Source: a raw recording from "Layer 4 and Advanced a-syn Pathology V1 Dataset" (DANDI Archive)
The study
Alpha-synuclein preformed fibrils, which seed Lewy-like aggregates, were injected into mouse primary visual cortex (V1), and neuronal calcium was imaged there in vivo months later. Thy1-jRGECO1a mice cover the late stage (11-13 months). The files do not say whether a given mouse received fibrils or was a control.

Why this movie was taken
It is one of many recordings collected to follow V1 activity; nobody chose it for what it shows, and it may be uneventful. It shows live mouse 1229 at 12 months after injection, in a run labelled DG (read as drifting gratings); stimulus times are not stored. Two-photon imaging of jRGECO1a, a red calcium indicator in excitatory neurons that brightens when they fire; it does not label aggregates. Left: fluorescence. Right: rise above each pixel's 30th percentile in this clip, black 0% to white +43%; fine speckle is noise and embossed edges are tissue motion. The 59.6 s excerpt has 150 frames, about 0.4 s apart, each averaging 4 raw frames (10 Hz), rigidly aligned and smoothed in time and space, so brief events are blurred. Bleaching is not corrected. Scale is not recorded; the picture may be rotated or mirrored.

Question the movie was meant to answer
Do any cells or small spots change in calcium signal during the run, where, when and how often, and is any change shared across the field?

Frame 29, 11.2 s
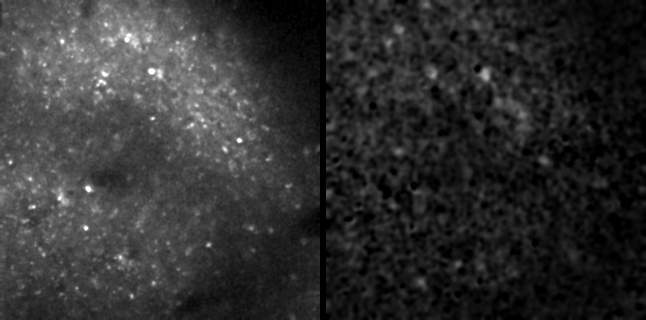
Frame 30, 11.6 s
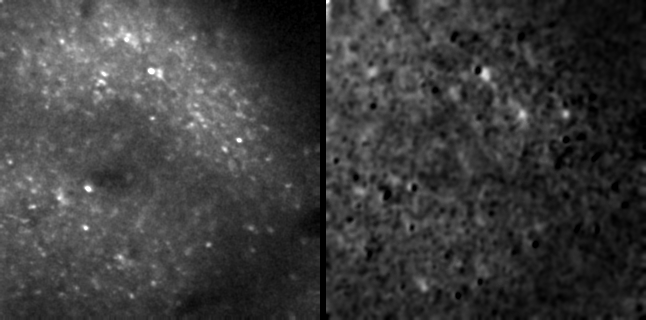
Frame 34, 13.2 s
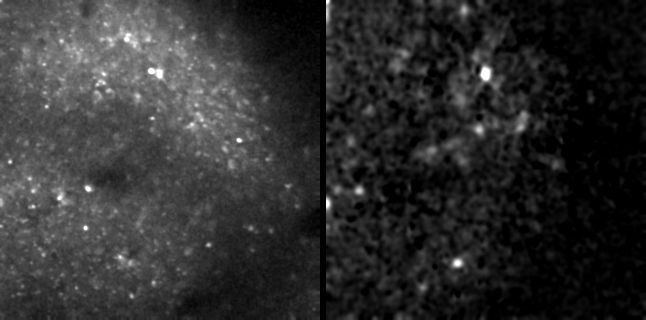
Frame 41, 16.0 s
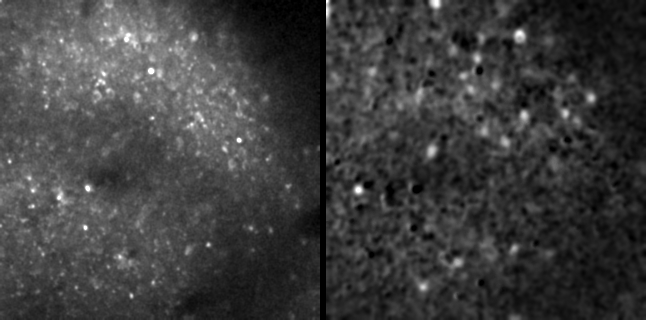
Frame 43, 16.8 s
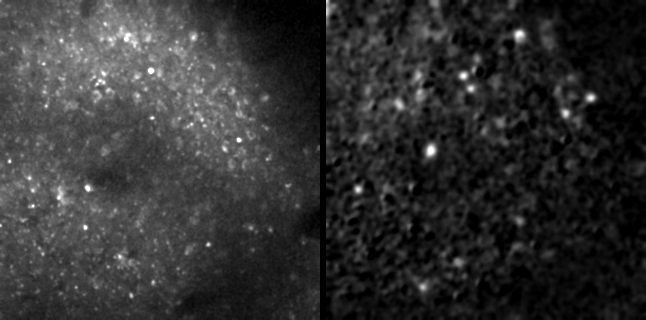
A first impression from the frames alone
About the same set of cells comes back roughly 28 s later, in two epochs. Frames: the group active at 11-17 s largely reappears at 39-45 s. The neuron beside the very bright punctum is strong at 13.2 s and 40.8 s. The mid-band structures are strong at 15.2 s and 40.8 s, and the repeating lower-tissue structure at 15.2 s and 42.4 s. The left lower-tissue spot is strong at 16.0 s and 39.6-42.4 s. An upper-band site not followed in the notes is raised at 16.0 s and 44.0 s. The inner-flank neuron, treated in the notes as a single burst, is raised at 16.0-17.2 s and again, more weakly, at the same place at 40.8 and 44.8 s. Many of these lags are near 28 s, or about seven of the 4 s cycles. Inference: a stimulus list that repeats would recruit the same tuned cells, or an internally generated ensemble is reactivated. The main rival is that the image is softer in much of both epochs, so a repeated depth displacement could bring the same cells into view. The 44.8 s return falls in a sharper image, which argues against depth as the whole cause.

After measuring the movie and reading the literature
Same spots brighten in two unsettled spells
In one recording of a mouse's visual cortex, 10 of 15 spots that brightened in one spell brightened again in a second spell, both while the image was disturbed; the cause was not recorded and an exact 28-second repeat is not established.

The tests that would settle cause, alignment to running, pupil or stimulus times and a z-stack, cannot be run: none of these data are stored. What can be tested is whether the same places brighten twice, and when.

They do. Of 15 spots chosen only from the first spell (11-17 s), 10 are raised again at 35-45 s, against 0-3 in control windows; of 8 chosen only from the second, 6 were raised in the first. The named cells beside the bright punctum, mid-band, lower tissue, left edge and inner flank all return. The match is partial: one upper-band site fires only in the first spell and another cell only in the second. This is one movie and one pair of spells.

The 28 s figure does not hold up. Onsets are 24 s apart, ends 28 s, and sites prefer 20-30 s. A population test peaks at seven 4 s cycles (p=0.006 over lags), but the image-similarity trace itself repeats best at 27.6 s, random background shows a smaller peak at the same lag, and the site peak vanishes after motion, blur and global signal are regressed out. That meets the reader's refutation condition, although regression would also remove firing tied to movement. None of 4 other grating movies shows the lag.

Could processing or optics produce it? Raw frames were averaged by four, smoothed and rigidly aligned, which cannot undo depth shifts and turns motion within a frame into blur. Lateral blur predicts at most 0.04 where 0.2-0.57 is seen. A shared optical change is present: static puncta and background also recur between spells (0.55 and 0.59, against 0.71 for sites), but none of 408 such positions exceeds 0.05, and 9 of 15 sites stay raised in sharp frames. Baseline per pixel comes from the same clip, and the 60 s excerpt holds only these two spells, so periodicity cannot be judged from it.

I favour, at about even odds, two bouts of movement or arousal raising responses of the same cells. That is inference. Site activity follows image disturbance overall (-0.71), but hardly at all outside the spells (0.03), and only 2 of 5 other movies show the link. Depth shift and a repeating stimulus list remain open.

The nearest paper opened, PMC5030095, reports locomotion-raised V1 responses during gratings; PMC8376248 reports recurring V1 ensembles. Nothing established here is new. The record does not mention it, and no source paper was found. The mouse's treatment is unknown, so this says nothing about pathology.

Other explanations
1. Repeating stimulus list at 28 s (about 0.2, alone or with state). For: 4 s cycle; raw 7-cycle peak; cycles 2-9, 3-10, 4-11 match, weakly 5-12 and 6-13. Against: 0-7 and 1-8 do not; peak lost after regression and shared by background and the image trace; 0 of 4 other grating movies. Regression can also remove activity coupled to movement, so this is unproven, not excluded.
2. Repeated depth displacement (about 0.25 as main cause; a likely contributor). For: recurrence of 0.55-0.59 in puncta and background, change-map correlation 0.67 outside sites; z-motion changes intensities in running mice (PMC7318612). Against: 0 of 408 control positions exceed 0.05; staggered timing; five puncta change by about 5% or less; 9 of 15 sites persist in sharp frames. No z-stack, so the depth test cannot be run; control positions exclude the active sites by design.
3. Internally generated replay (about 0.05). For: same set twice. Against: site lags scatter 20-30 s; two events only.

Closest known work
Nearest: PMC5030095 (opened, passages): V1 two-photon imaging during gratings; locomotion raises excitatory responses, 47% responsive. Same: V1 excitatory cells, gratings. Differs: running measured, GCaMP6f, no fibril model. Left as new: only an unproven 28 s period.
PMC8376248 (opened, passages): V1 ensembles recur within sessions and over weeks, tested against shuffles and locomotion. Differs: many events, multiplane control.
PMC7318612 (opened, passages): axial displacement with locomotion mimics V1 synaptic signals; boutons, measured z.
PMC6181368 (opened, passages): Thy1-jRGECO1a V1 responses to eight-direction gratings, repeated trials; no state epochs in passages read.
PMC8643497 (opened, passages): fibril-seeded mice, somatosensory cortex, raised activity, synchrony and whisking response; no 28 s recurrence in passages read.

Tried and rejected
Shared-baseline set correlation 0.84: inflated; after regression it was 0.00 (null median 0.13), a result against a set beyond motion/blur/global state, though regressors separating the spells also remove the spells.
Whole-clip site selection (13 of 60): replaced as main evidence by selection from one spell. Reverse control was uninformative: picking from quiet windows gave only 1 and 2 sites, and the single one from 2-8 s was also up in both spells.
Lateral blur: simulated, rejected.
Timing test near 28 s, per-site jitter in whole cycles: p=0.004 and 0.046 raw, 0.04 and 0.06 after regression: suggestive only.
Removing five components of static positions: max-p 0.05 and 0.10.
Laplacian sharpness: dominated by fine noise; replaced.
Synthetic repeats of amplitude 0.10 or more survive regression; no-repeat version p=0.07. They were not tied to movement, so they do not show that state-locked repeats would survive.

